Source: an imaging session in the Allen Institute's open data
# Familiar images set a standing level of interneuron activity in visual cortex, and drinking loosens its link to running

A picture flashed for a quarter of a second might be expected to cause a brief burst in inhibitory neurons and little else. In the primary visual cortex of this trained mouse, it did more. Each familiar picture held the inhibitory neurons at its own level of activity, which lasted through the blank gaps between flashes. One picture out of eight gave the highest level in 62% of the cells, and its effect partly resembled that of an empty screen.

The mouse also had a revealing habit. She ran briefly while drinking almost every reward. Running normally excited nine in ten of these neurons, yet this run recruited them only weakly.

## The circuit and the experiment

Other work has divided cortical inhibitory neurons into a few families. Parvalbumin (PV) cells inhibit the cell bodies of excitatory neurons, and somatostatin (SST) cells inhibit their dendrites. Cells that express vasoactive intestinal peptide (VIP) are concentrated in the upper layers and mainly inhibit SST cells, which inhibit them in return. Layer 1 contains further types. More activity in inhibitory cells therefore need not mean more inhibition of excitatory cells.

Here all these families carried the calcium indicator jGCaMP8s, with no label to tell them apart. The recording followed 788 cell bodies in a column about 400 µm wide, at eight depths from 37 to 326 µm, about 9.5 times a second. Cells lying above one another were hardly more alike than other pairs, so double counting is unlikely. Activity is given as the percentage rise in fluorescence above baseline (ΔF/F), and differences as percentage points.

The mouse, a six-month-old female, was at the final stage of training on a change-detection task. A natural image appeared for 250 ms every 750 ms, with grey in between. After a variable number of repeats it was replaced by another of eight images, and a prompt lick earned water. Five minutes of grey screen came before and after the hour-long task, followed by ten showings of a 30-second movie. The head-fixed mouse was free to run on a wheel.

She caught 103 of 127 changes (81%), typically in 0.45 s, and received five free rewards at the start. She was also impatient. She made 743 unrewarded bouts of licking, typically 3.7 s apart. After withholding for three seconds, she licked at 32% of unchanged flashes.

Two expected results held. Running raised mean activity from 6% to 30%, with 707 cells positively related to speed and only 19 negatively. A changed image evoked about three times the response of the preceding repeat (8.2 against 2.8 points), with a reliable enhancement in 58% of cells.

## 1. Each image holds the network at its own level

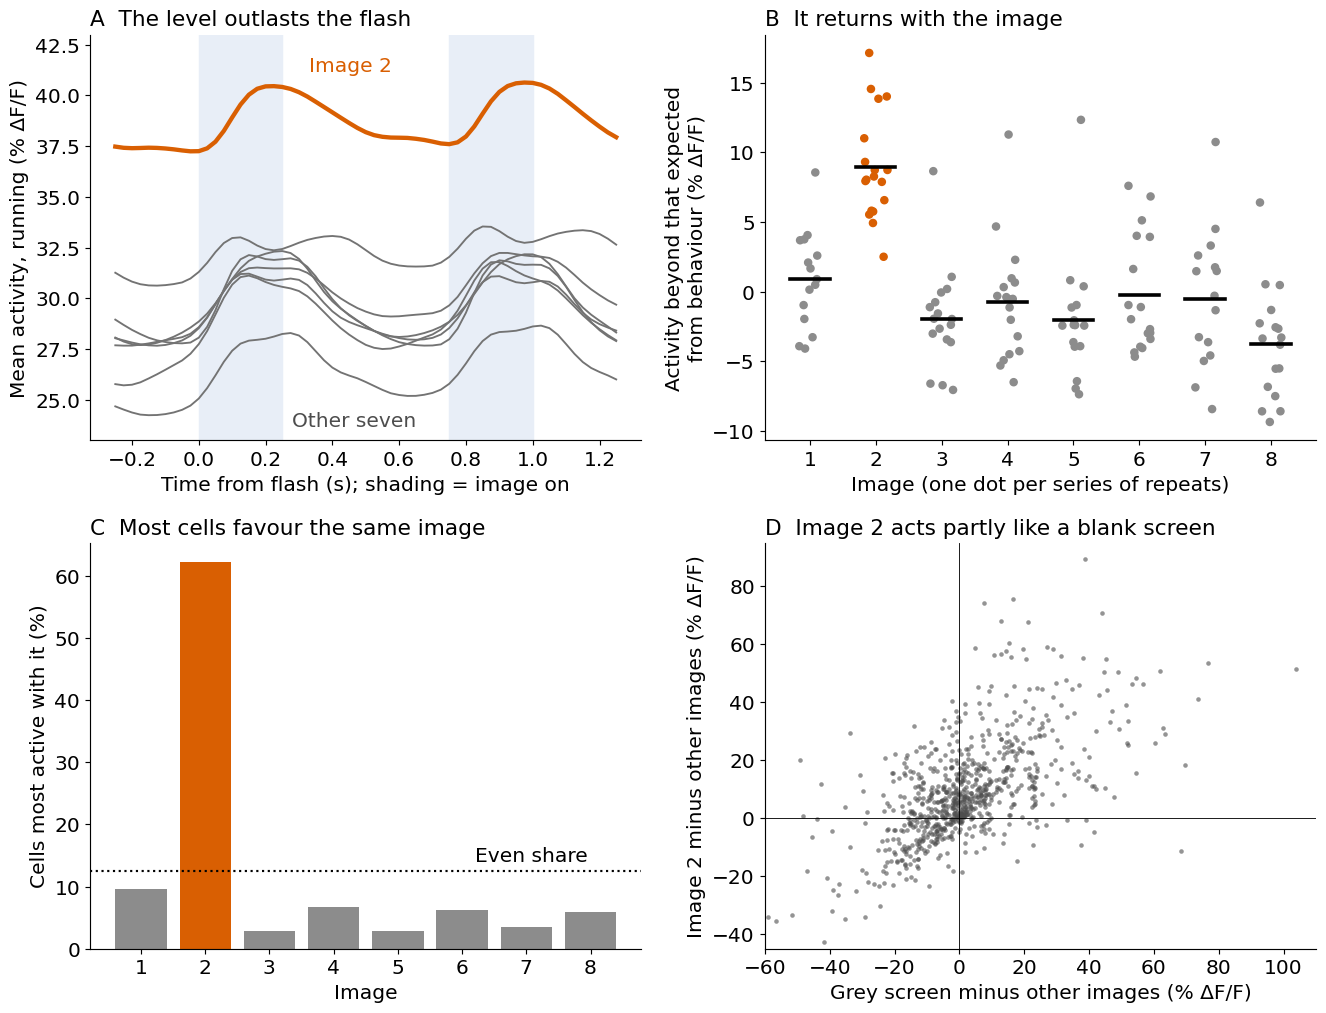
In 96% of cells, average activity depended on which image was being repeated, after allowing for running, licking and reward. For the median cell, the best and worst images differed by 18 points. The rise and fall with each flash was only 5 points, but calcium signals smooth out fast changes. With their decay approximately removed, the flash rhythm was comparable to the difference between images, or larger.

Most cells agreed on the best image. The one called image 2 here gave the highest level in 490 cells, where an even split would give about 99. It raised the population mean from 29% to 39% during running, and from 3% to 14% at rest. Its share of cells was 63–77% at each depth down to 251 µm, falling below 40% in the two deepest planes. Yet the ripple that it caused with each flash was no larger than that of the other images. It lifted the whole cycle, gap included (panel A).

After a change, the fluorescence moved halfway to its new pattern in about 1 s and needed about 5 s to get 90% of the way. Much of this lag may be calcium accumulating, because on one estimate of the underlying firing the new pattern was at full strength from the first flash. Once established, the pattern was distinctive. A single snapshot at the end of the grey gap identified the image 99% of the time in held-out stretches of the task. Lingering calcium contributes to this too. With its decay approximately removed, a noisier measure, accuracy was 45%, still well above the one in eight expected from guessing.

Drift cannot explain the preference, because the population rose above expectation in all 18 series of image 2 across the hour (panel B). The surrounding mesh of fibres, the neuropil, shared the preference, but its fractional change was at most about half that of the cell bodies. General arousal is unlikely to be the whole explanation. A cell's gain from image 2 was only modestly related to its gain from running (correlation about 0.3).

A broad shared preference would arise if interneurons pool input from the same local network. Its survival through the gap suggests that this input outlasts each flash, although calcium signals cannot give the true time constant.

## 2. The favoured image behaves partly like no image

The grey periods offer a clue to what is special about image 2. Cells that were more active on a blank screen than with the other seven images also tended to be more active with image 2. Cells that needed pictures tended to fall back with both (panel D above). The correlation across cells was 0.4–0.7, at rest and in running, using separate reference images for the two comparisons. Of all eight images, image 2 left the population closest to its blank-screen pattern.

Much of the apparent preference may therefore be suppression by the other seven. In the resting mouse, mean activity was 12% on grey (about 8% before the task and 16% after) and 14% with image 2, but only 3% with the rest. Running told a similar story. At matched speeds and against one fixed baseline, the two grey periods gave 34% and 39%, image 2 gave 39%, and the other images gave 30%.

Other work provides a plausible mechanism. VIP cells favour weak contrast and are suppressed by strong contrast, while SST cells have the complementary preference (Millman et al., 2020). My guess is that image 2 put little contrast on the part of the visual field served by this column. It would then recruit less of the inhibition that holds other interneurons down. The pictures were not available to check this.

This account is incomplete. Image 2 still evoked a response with each flash. And the movie, hardly a blank screen, gave the highest resting activity of all, at 21%. The suppression may belong to familiar flashed images, or to doing the task, more than to visual contrast as such.

## 3. Shallow cells climb between flashes, mainly in a moving mouse

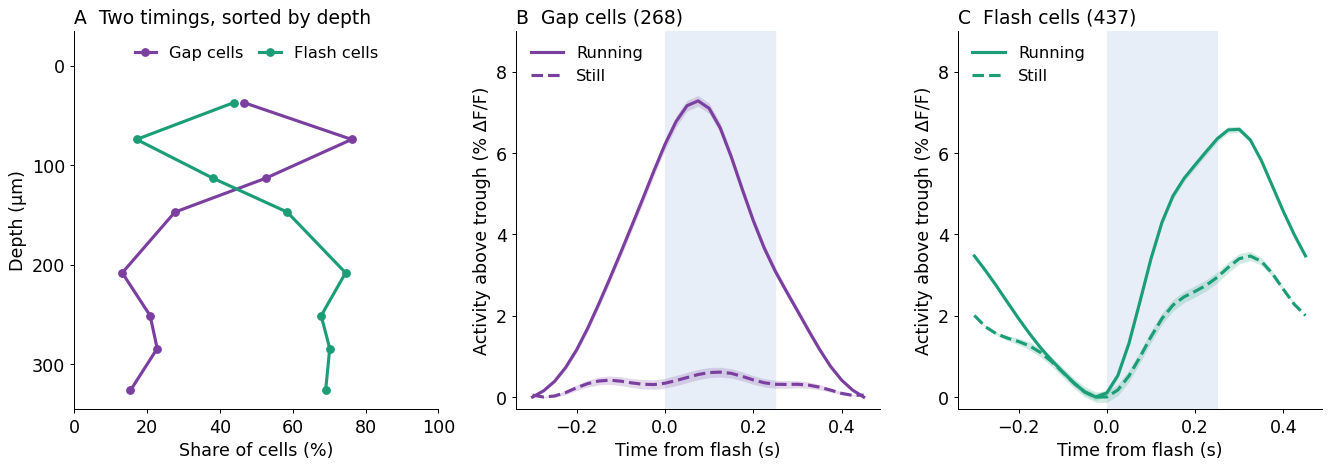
On top of these levels, cells followed the flashes with two different timings. A third of them (268, the "gap cells") climbed during the grey interval, peaked within about 0.1 s of image onset and then fell. Another 437 ("flash cells") rose only after the image appeared and peaked at about 0.3 s. The division is not absolute, as 100 gap cells also had a reliable rise after onset.

Depth sorted the two. Gap cells made up 76% of the population at 74 µm and about half in the planes just above and below. They were only 18% below 200 µm, where about 70% were flash cells. The climb was present in the uncorrected fluorescence of the cell bodies and virtually absent from the neuropil around them.

The gap cells' rhythm depended almost entirely on movement. It spanned 7.3 points during running and about 1 point or less when the wheel was still. Flash cells kept about half of their modulation at rest, going from 6.6 to 3.5 points.

In this task, identified VIP cells are known to ramp up between familiar images and to be suppressed when the image arrives (Garrett et al., 2020). Many gap cells are thus probably VIP cells, perhaps mixed with layer 1 types. That study found clear ramping in stationary mice as well, but it counted anything under 5 cm/s as stationary. By that definition, the gap cells here also kept a rhythm of about 2 points.

The ramp need not be a prediction of the next flash. Gap cells were strongly excited by running even on a blank screen, gaining 34–38 points against 11 for other cells. A steady drive from running, interrupted by inhibition at each flash, would produce the same ramp and would explain its near absence at rest. No flashes were omitted in this session, so expectation and recovery from inhibition cannot be separated.

## 4. A run made while drinking recruits the network only weakly

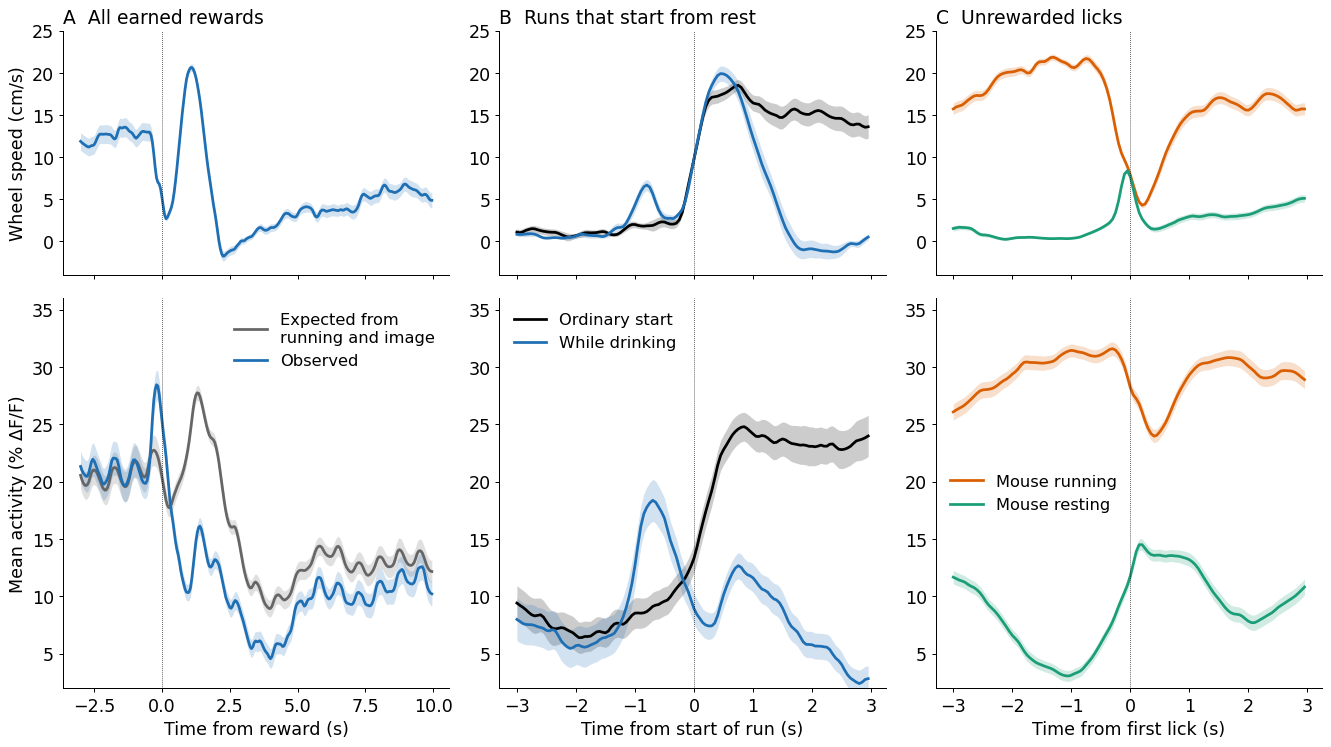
After 106 of 108 rewards the mouse drove the wheel above 10 cm/s while she drank. The average burst peaked near 20 cm/s, her usual running speed, about a second after the water arrived, and was over a second later.

Given how the cells followed running and images at other times, mean activity during this burst should have been 24%. It was 13% (panel A). The shortfall appeared after 99 of the 103 earned rewards and was equally large in both halves of the session. In all, 690 cells (88%) fell reliably below expectation, and only 25 exceeded it. The deficit shrank to 4 points by 3–5 s and to under 2 points after 8 s.

Runs that began from rest give a direct comparison (panel B). Over their first second, 47 ordinary starts and 32 drinking starts had nearly identical speeds of about 16.5 cm/s. Ordinary starts raised activity 15 points above its earlier resting level, and drinking starts 4. In gap cells the contrast was 17 points against about 1. The drinking runs were shorter, but brevity is an unlikely explanation, because a much smaller lurch before an unrewarded lick raised activity by 9 points.

The image change was not responsible, since missed changes produced no deficit. Licking may contribute. Unrewarded bouts of four or more licks produced a deficit of about 3 points, compared with 12 after water. Rewarded bouts were longer, typically 13 licks, so the water and the act of drinking cannot be fully separated.

This runs against a simple expectation from other work, in which reward activated most VIP cells across the cortex during early learning of an auditory task (Szadai et al., 2022). Here the VIP-like gap cells fell 16 points short, against 9 in other cells, in proportion to their stronger drive from running. The brief peak near reward time began before the water arrived, with the image change and the first lick.

These cells may follow an internal state that usually accompanies running, more than the leg movements themselves. My guess is that consuming a fully expected reward briefly withdraws an arousing input, such as acetylcholine, even while the legs move. The movement itself may also differ, since the wheel cannot distinguish a true run from pushing towards the spout.

## 5. Activity before a lick mostly accompanies body movement

When the resting mouse made an unrewarded lick, 78% of cells had already increased their activity before her tongue reached the spout (panel C above). The rise averaged 4.5 points in the moments before the lick, and it grew with depth, from 1.8 points at 37 µm to 7.3 at 326 µm. By the time of contact the mean had risen about 8 points.

This looks like a decision forming, but the mouse typically lurched on the wheel 0.3 s before licking. About 3 points of the rise came before the wheel moved, perhaps as she prepared the lurch. The population reached half of its peak only 0.15–0.25 s after the movement began. When she was already running, she braked to lick. Mean activity then showed almost no advance rise (under 1 point), and it dipped as she slowed.

The cells also added little to predicting whether she would lick at the next flash. Her movement, the image and the time since her last lick and reward gave a score of 0.72, where 0.5 is chance and 1 is perfect. Adding the neurons gave 0.73, about what time-shifted activity could achieve.

Misses tell a similar story. Activity was higher before missed changes than before detected ones (30% against 21%). But she was readier to lick at rest, rightly or wrongly, and caught 93% of changes then against 73% while running. The neural difference was no longer reliable once speed was taken into account. The response to the change itself was similar on hits and on the 24 misses, at 8.2 and 7.3 points. These cells appear to receive a signal about movement and state, with little evidence here that they carry the choice.

## 6. A blank screen preserves most partnerships but exposes an opposing group

With nothing to see, the network remained active and organised. One shared fluctuation accounted for 30% of its variance and closely followed running (correlation 0.87). Pairs of cells that fluctuated together on grey also did so during the task. The two patterns of pairwise correlation matched at 0.74, and still at 0.62 when only rest was compared. The match between grey and the movie was 0.50, not far below that for equally short stretches of the task (about 0.6). Common inputs and local wiring thus seem to set much of the structure that the task then uses.

One group changed sides. In the first grey period, brisk running lowered the activity of 93 cells by more than 5 points. An hour later, in the second grey period, running again lowered these same cells, by 14 points on average. During the task it raised them by 6 points, and during the movie by 7. Only nine remained clearly suppressed in the task. Most of the 93 were flash cells (75), and most lay below 200 µm (72). The exact count is uncertain. It falls to about 55 if slower walking is included, and only half of these cells visibly dimmed before the neuropil, which brightens with running, was subtracted.

Such context dependence is known for SST cells, which running excites mainly when there is visual input (Pakan et al., 2016; Dipoppa et al., 2018). In a circuit model, running makes VIP cells inhibit SST cells when the network is weakly driven. With stronger drive, the released excitatory cells more than repay that inhibition (Garcia del Molino et al., 2017). The deeper group here fits that account, though its identity is a guess.

## 7. Two cells switch between long high and low states

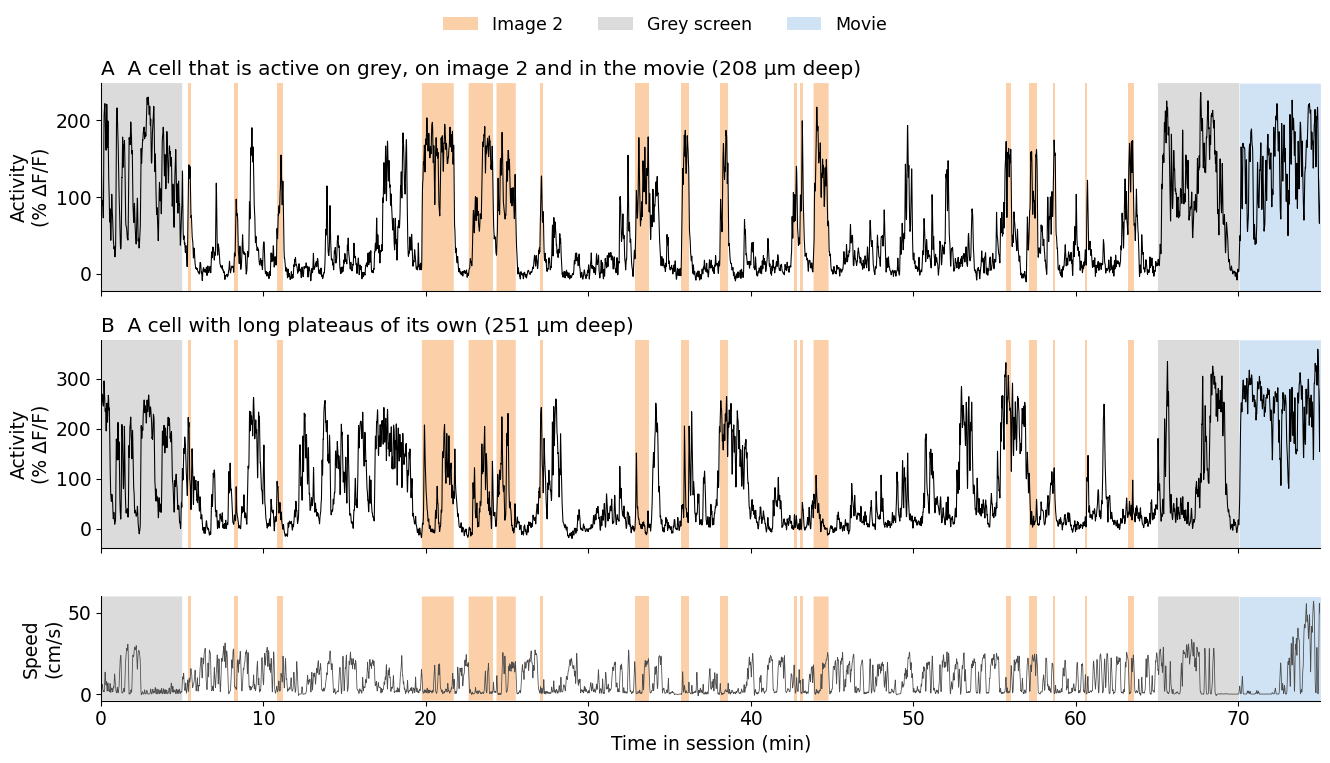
Two cells, picked out for their very large slow fluctuations, both largely ignored running. The first, at 208 µm, was an extreme version of the image effect. It averaged about 120% with image 2 and 110–125% on grey, but only 9–16% with three of the other images. After image 2 appeared it took about 8 s to reach its full level. It was also highly active in the movie, so it was not simply a detector of blank screens.

The second, at 251 µm, kept its own schedule. During the task it entered 42 plateaus longer than five seconds, jumping from about 20% to about 170%. The median plateau lasted 11 s and the longest two minutes, outlasting changes of image. Over the task, the median cell correlated with the population at 0.65, whereas this cell's correlation with even its best partner was only 0.28. Neither its neighbours nor its neuropil followed the plateaus, which argues against tissue movement. It stayed high for almost the whole movie.

Persistent firing supported by the cell's own membrane currents could produce such plateaus. So could an input that few other cells receive, or a dependence on where the eye was pointing. One cell cannot establish a type.

## What this session adds

In this column, the average activity of inhibitory neurons depended chiefly on two influences: the animal's state and the picture being repeated. Individual flashes added a rhythm whose timing varied with depth. Wheel speed was a good guide to the cells' activity except during drinking.

These are observations from one mouse on one day, without pupil measurements, recordings of excitatory cells or molecular identities. They do not show whether training created the standing levels. The interpretation does make a testable prediction: in a column that views another part of the screen, the favoured image should be whichever one is locally emptiest.

